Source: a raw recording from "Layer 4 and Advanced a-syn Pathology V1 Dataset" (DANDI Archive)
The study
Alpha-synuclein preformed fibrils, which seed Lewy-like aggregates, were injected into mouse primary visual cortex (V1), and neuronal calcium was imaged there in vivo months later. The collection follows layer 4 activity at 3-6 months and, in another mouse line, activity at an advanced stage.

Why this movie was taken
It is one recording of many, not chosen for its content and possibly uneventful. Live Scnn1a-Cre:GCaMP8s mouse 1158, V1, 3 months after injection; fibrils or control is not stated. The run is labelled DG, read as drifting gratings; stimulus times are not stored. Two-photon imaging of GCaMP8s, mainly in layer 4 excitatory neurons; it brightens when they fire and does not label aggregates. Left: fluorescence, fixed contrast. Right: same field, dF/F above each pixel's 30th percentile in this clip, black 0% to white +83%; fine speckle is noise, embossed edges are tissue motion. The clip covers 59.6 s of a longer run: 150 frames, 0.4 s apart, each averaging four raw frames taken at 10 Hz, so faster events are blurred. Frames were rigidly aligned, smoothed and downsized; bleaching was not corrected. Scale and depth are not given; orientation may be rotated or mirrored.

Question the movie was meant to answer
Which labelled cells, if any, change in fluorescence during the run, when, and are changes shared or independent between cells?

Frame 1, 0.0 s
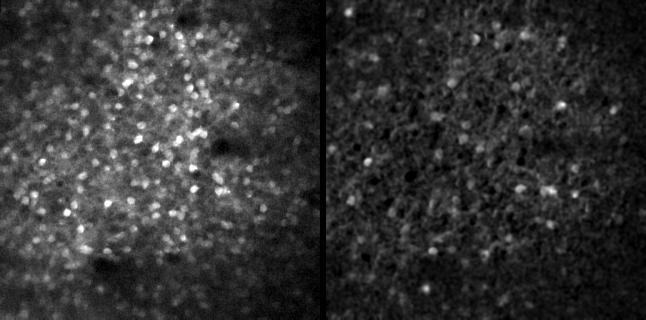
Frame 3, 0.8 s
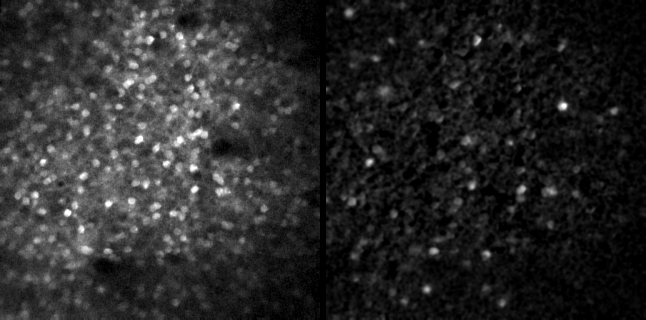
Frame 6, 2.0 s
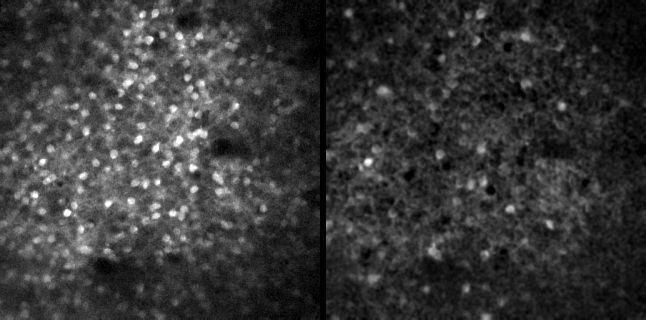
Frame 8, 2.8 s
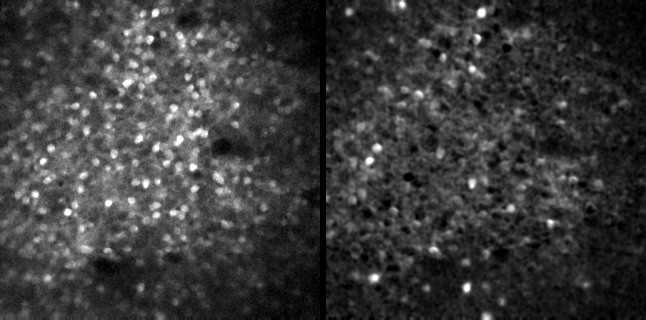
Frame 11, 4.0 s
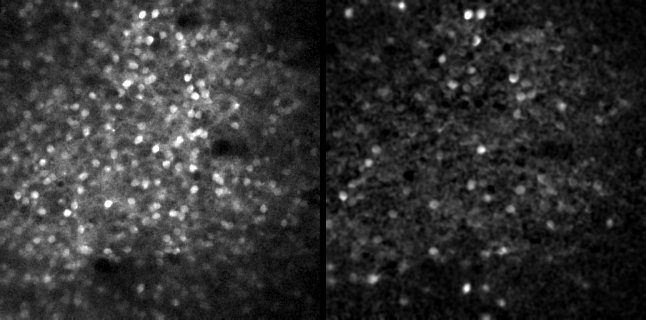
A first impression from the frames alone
The persistent early dark spots sit where cells later become repeatedly active. Two cell-sized spots stay below baseline through much of 0-6.8 s, while the shared signal and active-cell count are high. The first is seen from 0.0 to 6.8 s, the second at 1.6, 2.0, 3.2 and 6.8 s. By eye, each matches the position of a soma that is bright later. The first is raised at 11.6 s, strong at 13.6 s, and again at 30.4, 35.6-38.8, 45.6, 49.2 and 57.6 s, including during shared lows; it also looks bright in raw fluorescence from about 13 s. The second is strong at 47.6-52.4 s and 57.2-59.6 s. The notes blamed inhibition, then movement, for the dark spots and did not link them to later active cells. Inference: these neurons may be disengaged or suppressed in the early state and switch on in the later one. A 30th-percentile baseline makes an often-active cell look dark when silent, so active suppression is not shown. Slow drift bringing the cells into focus is the main rival.

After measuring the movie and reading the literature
Two early dark spots are ordinary visual neurons
Two cells that look dark in the first seven seconds are the same cells that look bright later; they really are dimmer early on, but one is still glowing well above its level in another run and the other is already giving small responses, so neither is shown to be switched off.

Two tests the claim needs most cannot be run: there is no stimulus or behaviour record and no z-stack. Cause is therefore untested.

The first reader linked two early dark spots to two cells that are bright later. That is right for 2 of 2. Their raw, neuropil-subtracted signal is low in the first 7 s, ranking 2nd and 1st lowest of 379 somata, and afterwards they are at or below that level in only 6 and 12 of 132 frames. So the early low is real and not only a display effect.

It is less special than it looks. Seven of 379 cells have their lowest window at the start, where chance gives 8.5, and early darkness predicts later activity no better than shifted traces. Dark spots stand out early because the surrounding tissue is bright: the number visible follows the panel background (rho 0.92). With a 10th-percentile zero both cells would be above baseline early, though still darker than their surround.

The cells also differ. A is never shown to be silent: even when dark it sits 1.57 times above its level in a spontaneous run of the same field. It has plateaus broken by low periods at about 18-28 and 55-57 s, not one switch. B has small events from 4.8 s that recur about every 4 s and grow after 44 s. That period is shared by most cells here and absent in the spontaneous run; I infer that it is the grating cycle. In the spontaneous run B rises with the population, opposite to early suppression.

The best case for suppression is A's negative relation to the early-active cells, the strongest of 379 (r -0.62, field-wide p 0.018). It disappears without neuropil subtraction (field-wide p 0.996) and is weak in the spontaneous run (-0.28).

Focus is unlikely as the main cause for A, whose 12 nearest cells stay steady, but A does follow one component of the quiet cells (0.41), and B's highest period, 48-54 s, is when tissue structure differs most. A small axial share is not excluded for either.

In the five other movies, cells dark for a window and active elsewhere are common. The nearest opened paper, on state-dependent layer 2/3 and layer 4 activity in V1 (PMC5030095), makes such variety expected. No source paper was found. The mouse's treatment is unknown, so nothing here bears on synuclein.

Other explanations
1. Early-state suppression or disengagement followed by switch-on (A about 20%, B about 5%). For: first-window lows and few later returns; A's negative relation to the early-active group at factor 0.7. Against: that relation depends on subtraction; A stays above its spontaneous level; A sits low again at about 18-28 and 55-57 s, without the early population surge; B's relation to the early group is not significant (-0.41, p 0.18) and +0.53 in the spontaneous run. A with B as one group: r 0.40, p 0.07; -0.20 in the spontaneous run.
2. Axial drift or focus (main cause about 10% for A, 10% for B; contributor to B's height at 48-54 s more likely). Against for A: its 12 nearest somata change 0.96-1.11 between A's low and high frames, A 0.81; inactive-pixel structure holds at 0.992-0.994 (best 0.995), and a blur control costing A 16% lowers it to 0.964. The control is lateral blur, not axial motion. For: A correlates 0.41 (p 0.01) with the first component of low-variance cells, and 7 of 379 cells fell more than A in its low frames. For B: the 48-54 s block is the structural outlier (0.960-0.990), the second component of low-variance cells correlates 0.83 with it, and one neighbour at 10.6 px follows it (0.70). Against for B: it rises 1.68-fold, its 12 nearest 0.80-1.28.
3. Different cells in dark and bright states. Unlikely for A (same footprint). For B the bright source is centred on the seed (0.2, -0.4 px) over a dim diffuse patch, so a partly overlapping source is possible.
4. Bleaching. Cannot make these cells rise while the median cell falls (early/late 1.10).

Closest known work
Nearest opened: PMC5030095 (passages). Calcium imaging of layer 2/3 and layer 4 excitatory and inhibitory V1 neurons; locomotion responses differ by cell type and context. Same: state-dependent layer 4 excitatory activity. Differs: running measured, mostly group statistics, no early-dark and later-bright cells, no fibrils. Left as new: only the one-clip behaviour of cells A and B.
PMC8643497 (passages opened): hyperreactive S1 layer 2/3, 9 months after striatal fibrils; slow fluctuations removed with a sliding 8th percentile, which differs from the single 30th percentile here. Differs: area, layer, age, question.
PMC5289925 (abstract only): stable yet distinct locomotion modulation of single V1 neurons. Differs: 14-day scale.
PMC6971207 (abstract only): layer 4 V1 excitatory neurons followed with gratings. Differs: plasticity over days.
PMC7318612 (abstract only): axial motion artefacts in two-photon imaging. Bears on the focus rival.

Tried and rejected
Special early period: cells darker than their median in the first window number 18, 9 and 5 at thresholds -0.08, -0.12 and -0.16; 85%, 58% and 38% of other windows hold more, so it is unexceptional. Robustly dark and active cells: 2 in the first window, median 1, range 0-14. On the display measure the first window is the densest of the starts sampled (29, later 0-24), as a brighter background predicts. Early darkness against later activity: rho -0.175, shift null mean -0.12 (95% -0.225 to -0.018). Repeated frames: none (minimum difference 16.6).
Could processing produce it? The percentile zero and black clipping produce the 'below baseline' look and its visibility, but not the raw early lows. Averaging four frames hides fast events. The excerpt (raw frames 534-1133 of 1500) makes 'early' arbitrary. Left-panel saturation flattens A's plateaus.

